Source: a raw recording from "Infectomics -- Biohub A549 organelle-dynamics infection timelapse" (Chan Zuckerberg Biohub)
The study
Live human lung adenocarcinoma A549 cells carrying a fluorescent reporter are filmed on Mantis, a label-free and light-sheet microscope, either uninfected or infected with Zika or dengue virus (MOI 5).

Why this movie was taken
It is one of 12 uninfected control fields (wells B1 and B4), a baseline for the infected wells; no virus or vehicle was added. It was not chosen for any event, and fields of one well may overlap. Top: fluorescence, green = G3BP1, a cytosolic protein that gathers in stress granules. The viral sensor (magenta) shows only background in this well, so these cells appear to lack it; no channel reports infection. Bottom: label-free phase of the same field, one plane. 44 frames, 27.6 min apart, from 4 h to 23.8 h after the other wells were infected (taking the archive's 'hours post perturbation' as the first frame); 0.183 µm per pixel. Fluorescence is a projection that may not span the cells' whole depth, at fixed contrast with gamma 0.7; the brightest parts can saturate. Bleaching, drift and focus are not corrected.

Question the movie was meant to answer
Without virus, how is G3BP1 distributed in the cells, and do its distribution, the cells' shape or their number change over about 20 h?

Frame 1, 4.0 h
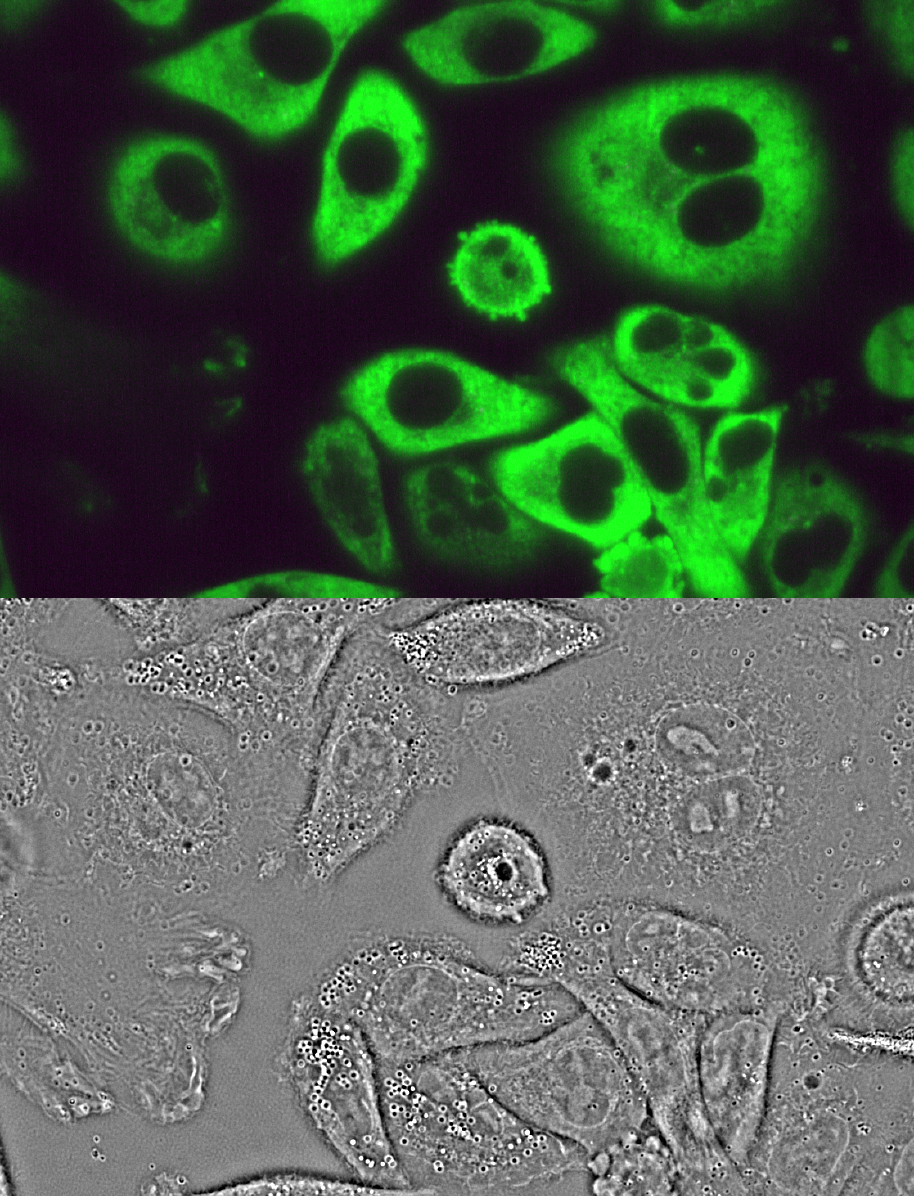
These A549 cells, an epithelial line from a human lung tumour, are growing without virus and are mostly unstressed by the G3BP1 readout. G3BP1 is an RNA-binding protein. In other work, when stress stalls translation, released mRNA binds G3BP1 and drives its condensation into stress granules; flaviviruses such as Zika and dengue can interfere with this. The control asks how G3BP1 and the cells behave over about 20 h without virus.

In most spread cells G3BP1 fills the cytoplasm diffusely and is excluded from the nucleus, with only rare small puncta and no field of granules. Its level differs widely between neighbours, probably through uneven reporter expression, although cell thickness also contributes. Phase shows nucleoli and many dark-rimmed vesicles or lipid droplets, abundant in some cells.

The population is uneven. One very large cell holds two nuclei, probably from failed cytokinesis or fusion, and a cell in the cluster has several G3BP1-free compartments, either nuclear lobes or vacuoles. A small round cell bears short surface protrusions, and could be dividing, poorly attached or dying. Another at the edge of the field is round, with G3BP1 throughout and no clear nuclear void, which suggests mitosis. A heavily blebbed cell below the cluster is probably dying.

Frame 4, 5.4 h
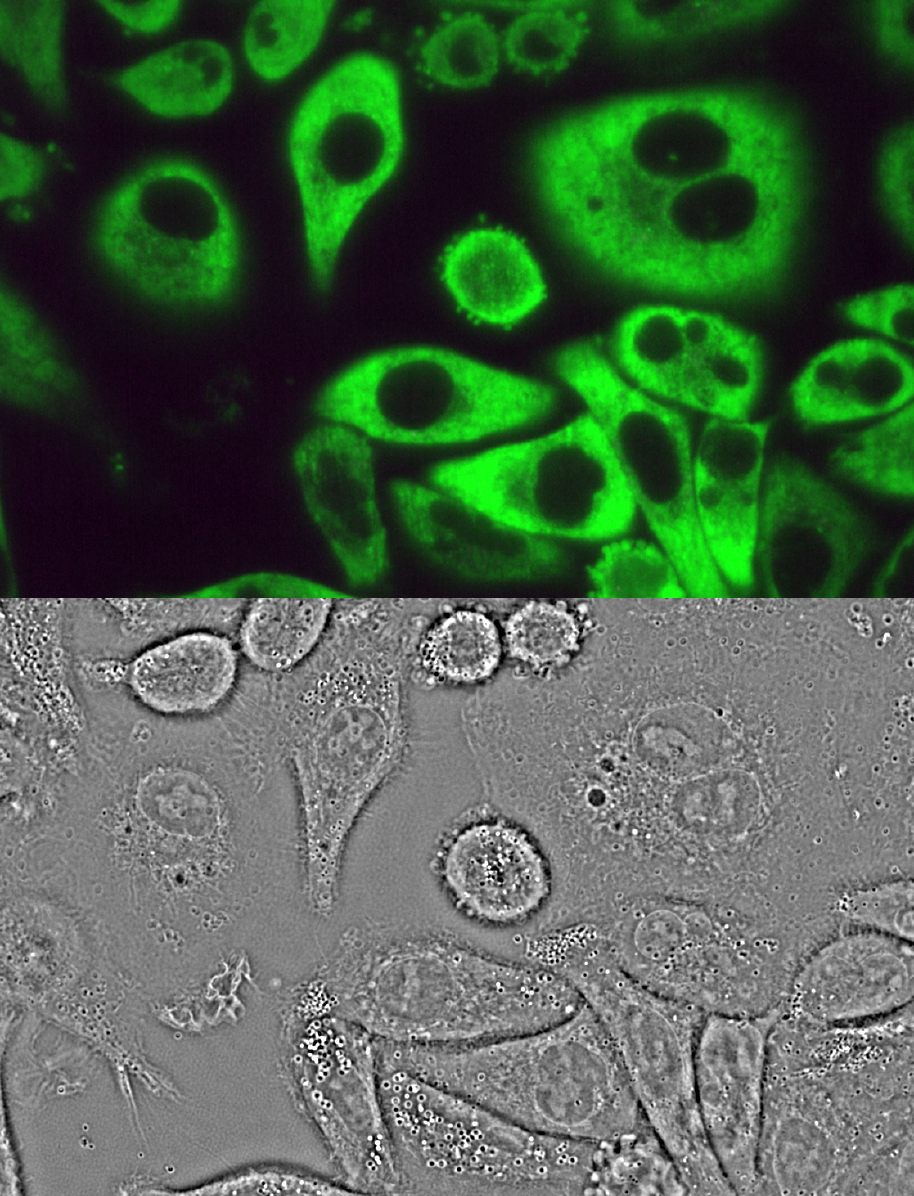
These unstressed cells are actively proliferating: two divide within this interval and a third completes a division. The spindle-shaped cell beside the binucleate giant rounds up by 4.5 h, its G3BP1 filling the former nuclear region, as expected when the nuclear envelope breaks down. It is a pair by 4.9 h, and by 5.4 h the blebbing daughters have G3BP1-poor centres, probably re-forming nuclei. The neighbouring triangular cell rounds by 4.9 h and yields two daughters with nuclear voids by 5.4 h. The round cell at the field edge has become two spreading cells, supporting the earlier reading of mitosis.

The isolated round cell has not divided or spread. Its G3BP1-free compartments fade from view, so it may be entering or held in mitosis, though poor attachment or a change in sampled depth remains possible.

G3BP1 stays mostly diffuse through these divisions, with no field of granules. The binucleate cell keeps both nuclei, and the heavily blebbed cell still retains G3BP1.

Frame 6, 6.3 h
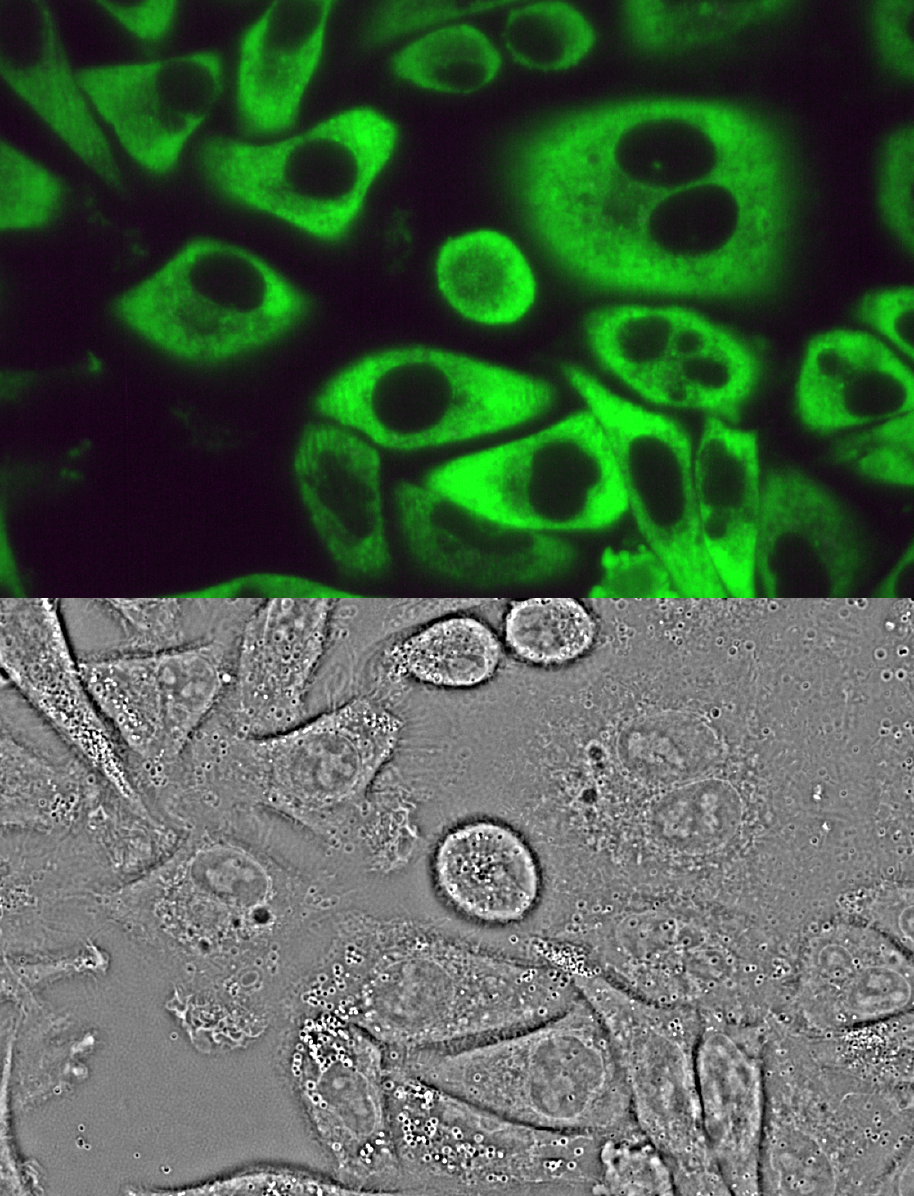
The newborn cells are leaving mitosis and starting to re-adhere, while unstressed interphase cells around them migrate. The daughters of the triangular cell have spread by 5.8 h, with clear G3BP1-free nuclei. The pair beside the binucleate giant is slower: its blebs are nearly gone by 6.3 h and its nuclear voids are sharper, but both cells remain rounded. Bleb loss probably reflects the actin cortex re-coupling to the membrane as mitotic contractility falls.

The teardrop-shaped cell withdraws its long tail and extends sideways by 5.8 h, then broadens, a change of polarity probably driven by new protrusion and rear contraction.

The isolated round cell loses its protrusions but neither divides nor flattens. More than two hours round is long for an unperturbed mitosis, so arrest or failed attachment gains weight, though its dimmer G3BP1 centre does not settle which.

G3BP1 stays diffuse without granule fields, so neither division nor migration visibly triggers condensation. The heavily blebbed cell persists, still G3BP1-positive.

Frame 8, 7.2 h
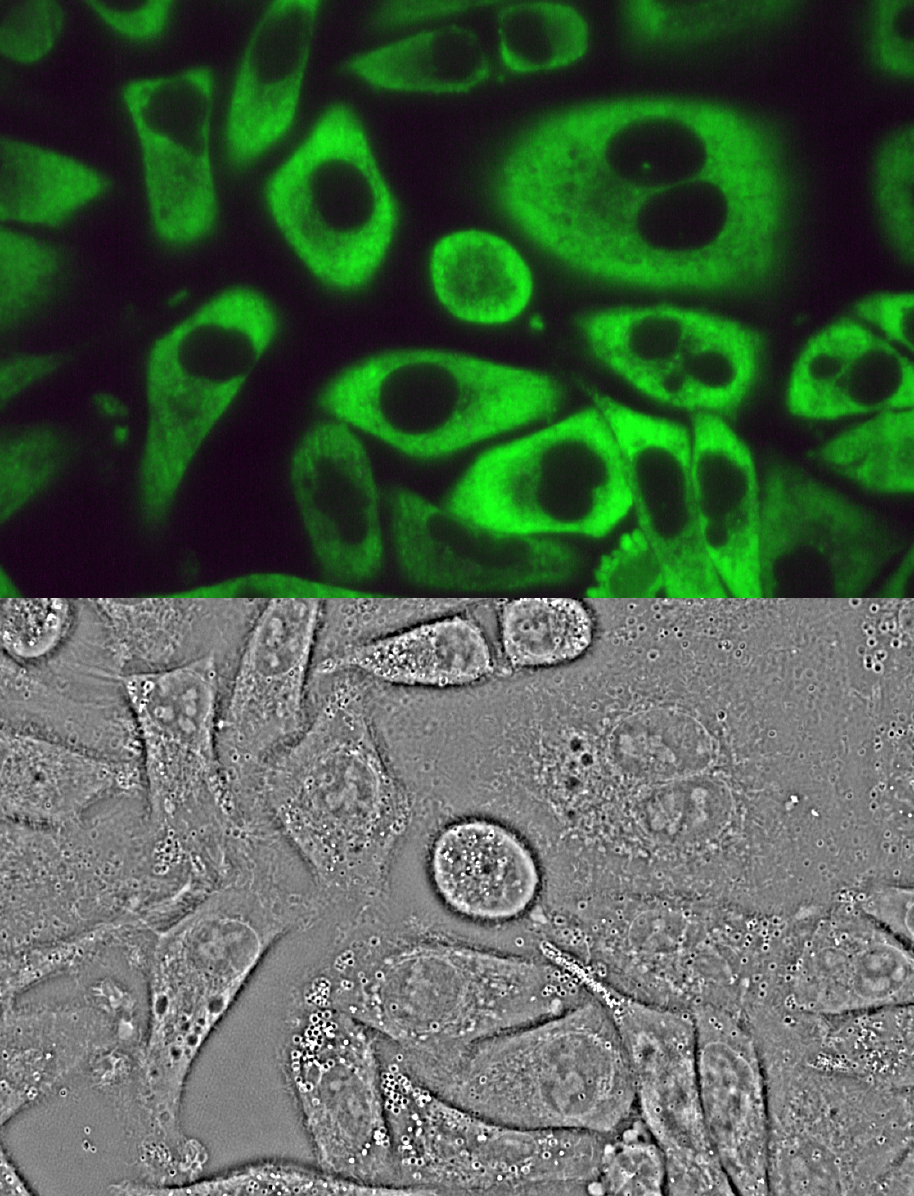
The unstressed cells are remodelling their adhesions and migrating, without G3BP1 condensing into granule fields. The single-nucleus cell beside the former teardrop cell shows this best: its ruffled edge advances away from the nucleus, the body stretches behind it and the nucleus follows by roughly 10 µm, as expected when actin-driven protrusion is coupled to adhesion and rear contraction. Several vacuoles, two at 6.3 h and at least three by 6.8 h, sit between nucleus and ruffle. They may be macropinosomes, since ruffles can engulf fluid, although lipid droplets or other vesicles are not excluded. The former teardrop cell itself passes from a broad triangle to an upright diamond, so its new polarity is not yet fixed.

The newborn sisters beside the binucleate giant recover at different rates. One spreads into a spindle; the other blebs again at 6.8 h, then smooths but stays compact, so its cortex had not settled as simply as the earlier note implied.

At the upper-left edge, the long spindle cell leaves its place and a round cell appears there by 7.2 h, possibly the same cell entering mitosis. The isolated round cell, now over three hours without dividing or spreading, still fits arrest or failed attachment.

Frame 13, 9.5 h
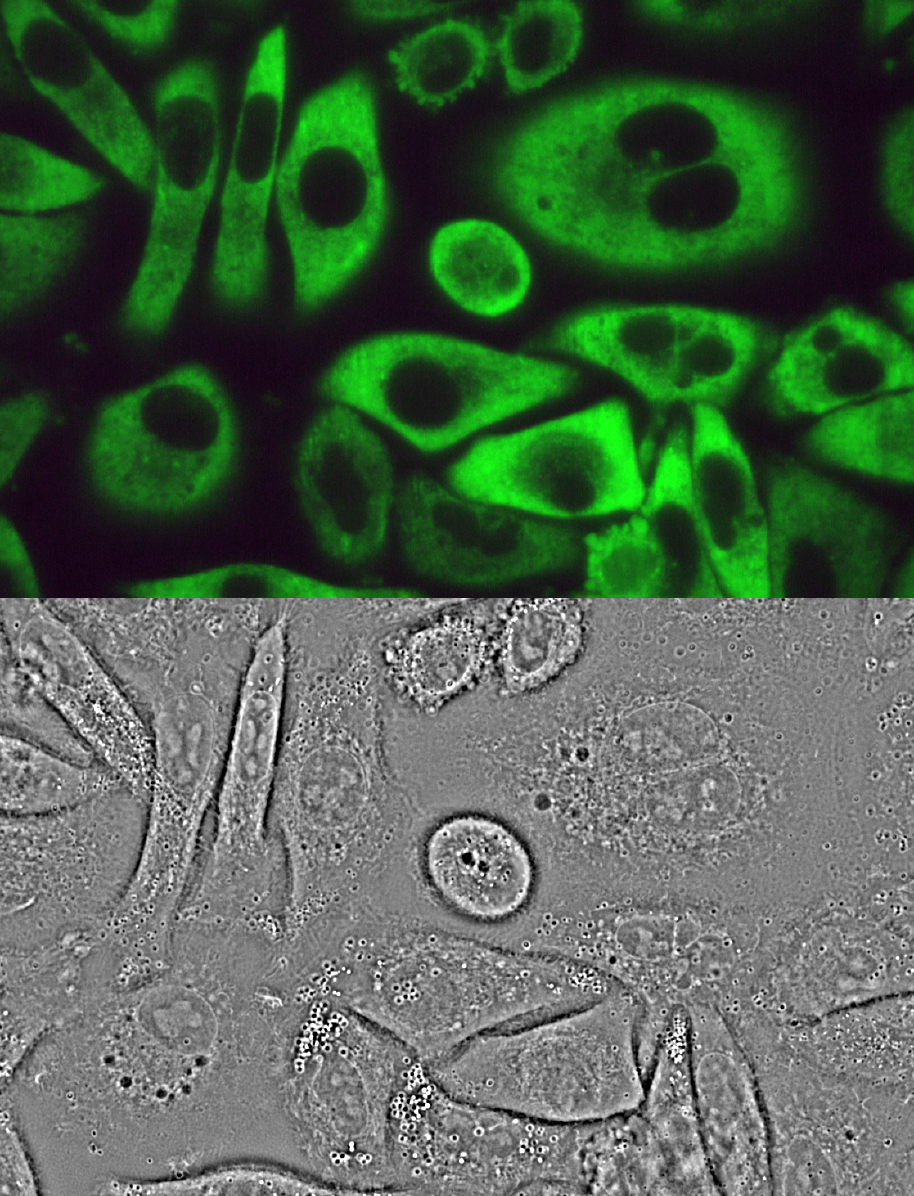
These unstressed cells keep changing adhesion and polarity, yet G3BP1 remains diffuse with no field of granules. The vacuole-bearing cell pulls in its stretched body by 8.6 h and becomes a broad, rounded cell without a clear front. Its vacuoles now form an arc beside the nucleus, which fits macropinosomes trafficking inward, although their origin remains unproven. The cells above it, the former teardrop cell among them, elongate alongside one another, probably by extending into free substrate.

The newborn sisters beside the binucleate giant lose ground: the spindle-shaped one rounds again by 8.1 h, and both bleb from 8.6 h. Their nuclear voids persist, arguing against renewed mitosis; sustained cortical contractility or early death could explain this.

The round cell at the upper-left edge gives way to an elongated cell with one nucleus and no division in view, so my suggestion of mitosis gains no support. The isolated round cell, unspread after 5.5 h, again shows prominent central vacuoles, making normal mitosis unlikely.

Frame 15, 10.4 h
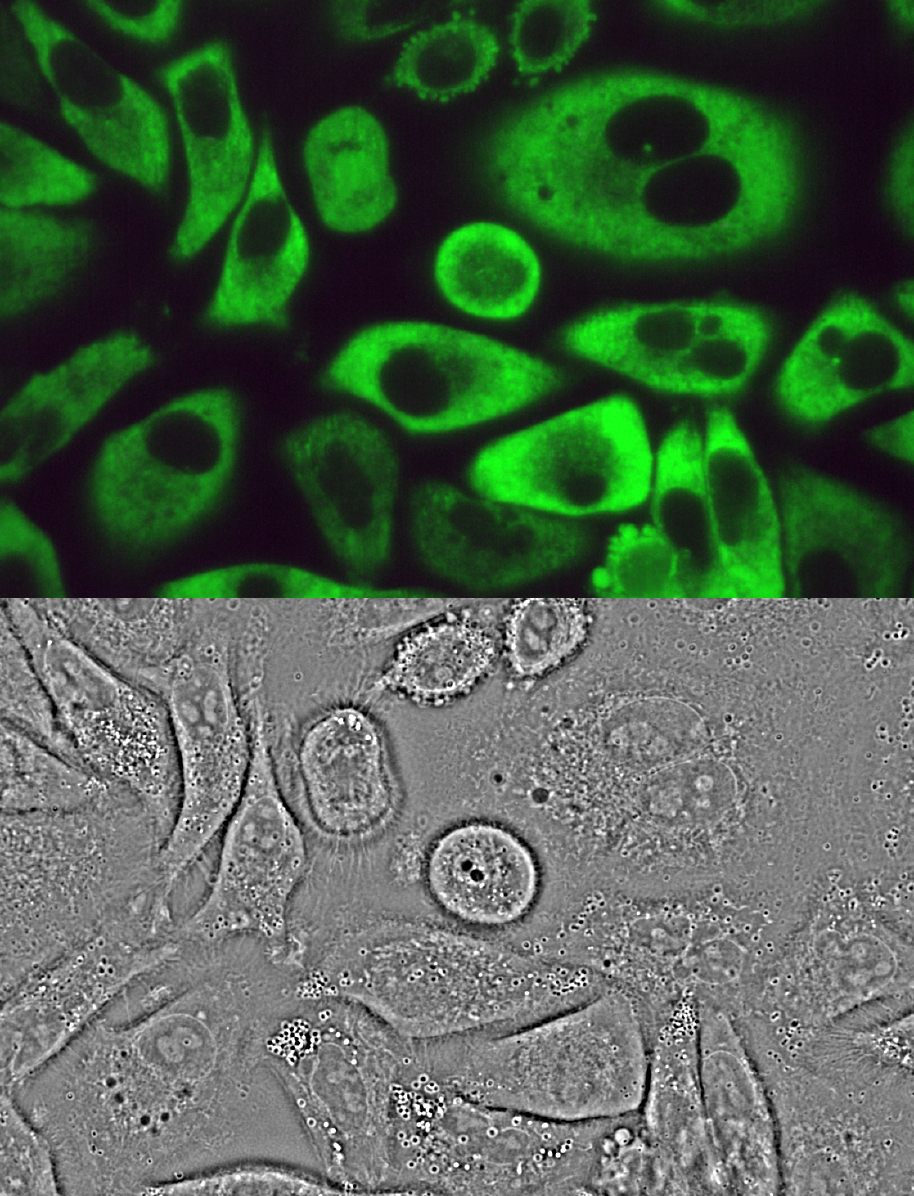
An unstressed interphase cell divides here, the fastest event of the interval. The former teardrop cell, now broad beside its two elongated neighbours, still has a sharp, G3BP1-free nucleus at 10.0 h, while its edges are already drawing in. By 10.4 h it has rounded into a smooth oval with fine fibres around it, probably retraction fibres still anchored to the substrate. G3BP1 now fills the former nuclear region, as expected after nuclear envelope breakdown, except for a dark band near one end and a fainter patch toward the other, which probably mark two segregating chromosome groups. A shallow waist suggests anaphase with furrowing beginning, so breakdown to segregation probably took under half an hour. This makes the isolated round cell's long persistence stand out; at 10.0 h it shows a sharp off-centre G3BP1-free compartment, nucleus or vacuole, that is lost again by 10.4 h.

The older sisters keep blebbing without re-spreading, and the vacuole-bearing cell lengthens again. G3BP1 forms no granule fields, even in the dividing cell.

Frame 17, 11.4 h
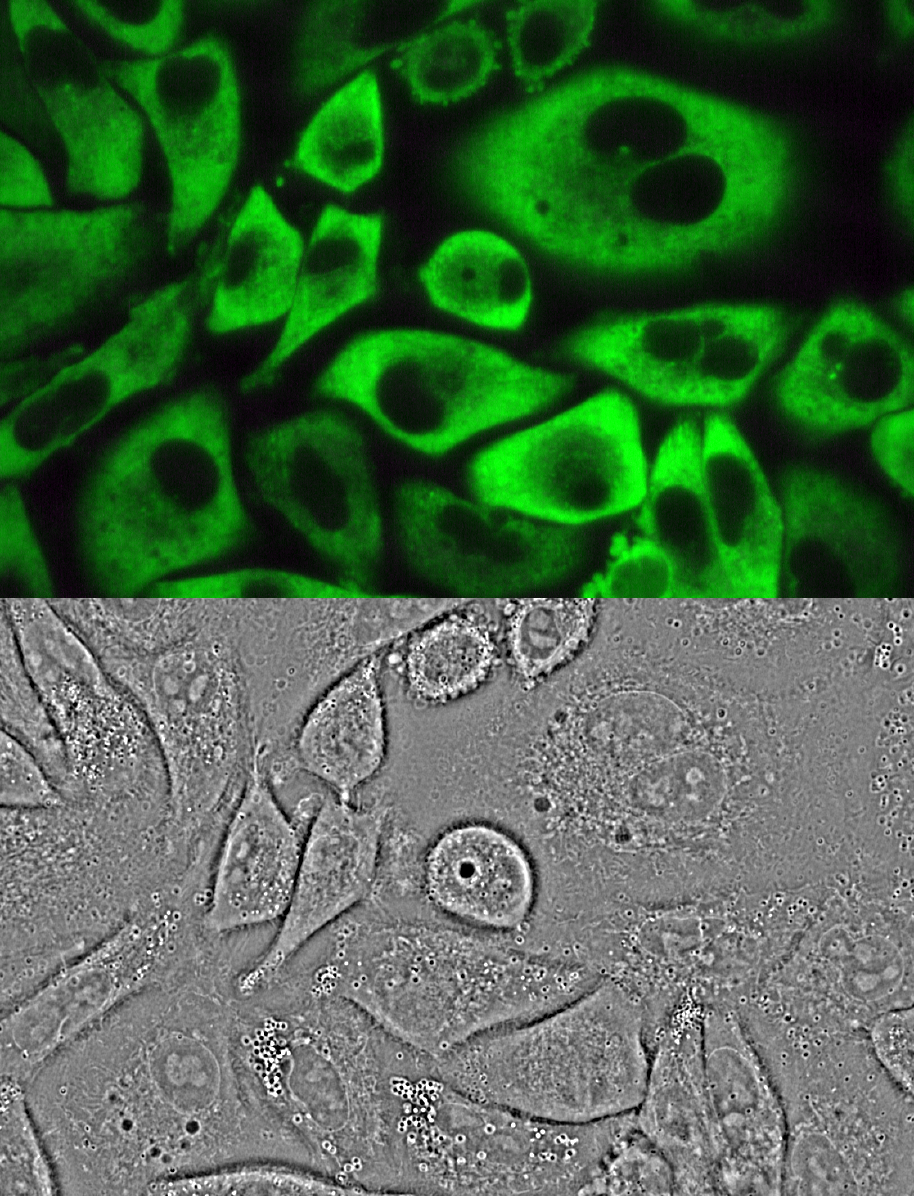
The dividing cell completes mitosis, confirming the earlier reading of anaphase with furrowing. By 10.9 h it is two daughters joined by a thin strand, probably the midbody bridge, which still seems to link them at 11.4 h, so abscission may lag behind re-spreading. Each daughter excludes G3BP1 from a curved band at 10.9 h, which fits chromatin being re-enclosed. These voids become more compact by 11.4 h as the nuclei re-form. The lower daughter is already a spindle with a long process beside its neighbour, in contrast to the older newborn sisters, which still bleb without re-spreading. That neighbour withdraws its upper tail and shortens.

The isolated round cell now keeps a sharp off-centre void through two frames and loses its circular outline, perhaps beginning to attach. An interphase nucleus would fit, which weakens mitotic arrest; its small central G3BP1-free hole matches a vacuole in phase. G3BP1 stays diffuse elsewhere, with rare puncta and no granule fields, even after division.

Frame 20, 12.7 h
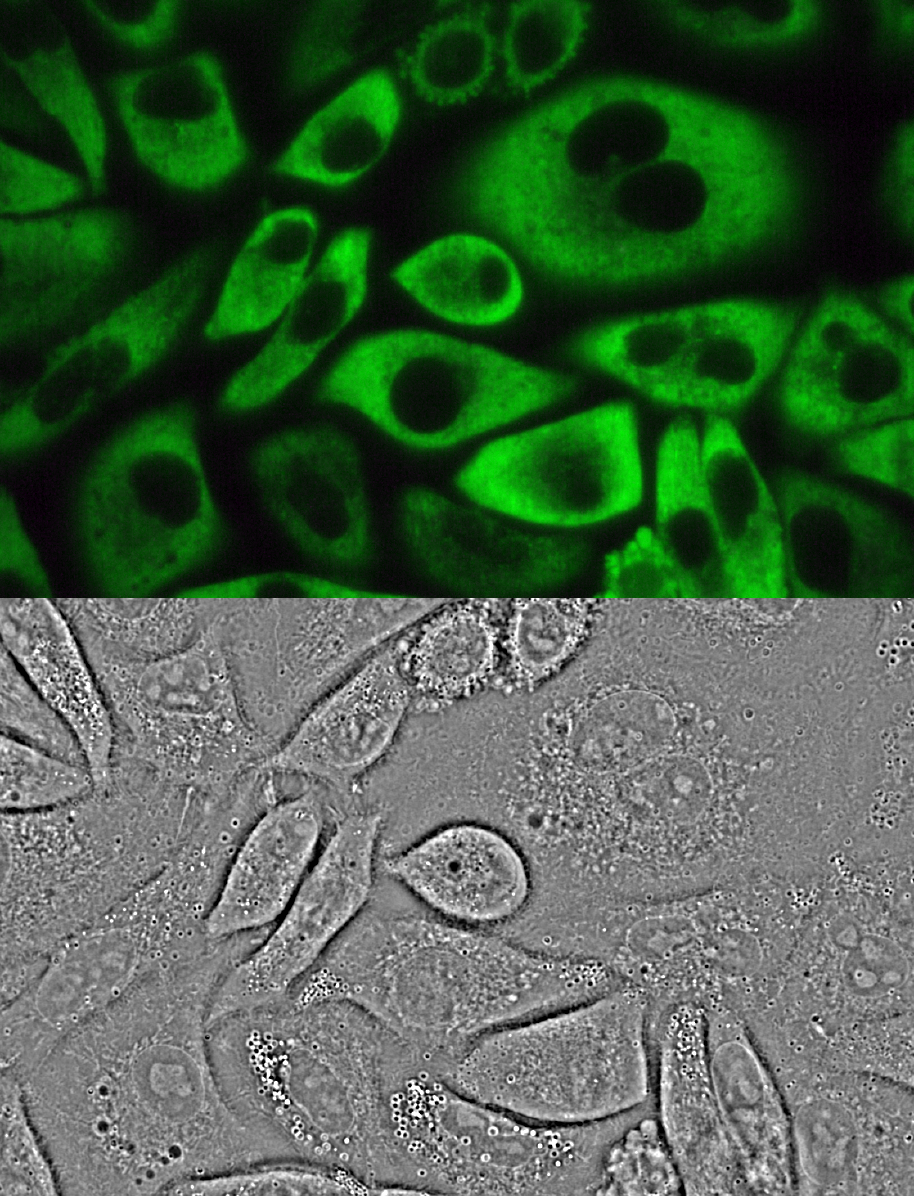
The long-rounded, isolated cell is breaking symmetry, while the unstressed cells around it retract and repolarise. By 11.8 h it has drawn out a pointed tip on the side away from its G3BP1-free void, and it keeps this teardrop shape to 12.7 h. The tip is probably a first stable adhesion under tension, but the bright phase rim shows that the body is still thick and little spread. The persistent void fits an interphase nucleus, making mitotic arrest less likely still. Its smaller vacuole shrinks in phase and fades from G3BP1.

The recent daughters elongate further; the strand between them is no longer clear at 12.7 h, which suggests but does not prove abscission. Beside the lower one, the neighbour's upper end pulls in until its nucleus lies just beneath it, consistent with rear contraction. Another cell nearby withdraws its long tail by 11.8 h.

The older sisters still bleb. No granule fields form; faint puncta fade as fluorescence dims field-wide, so their dissolution cannot be inferred.

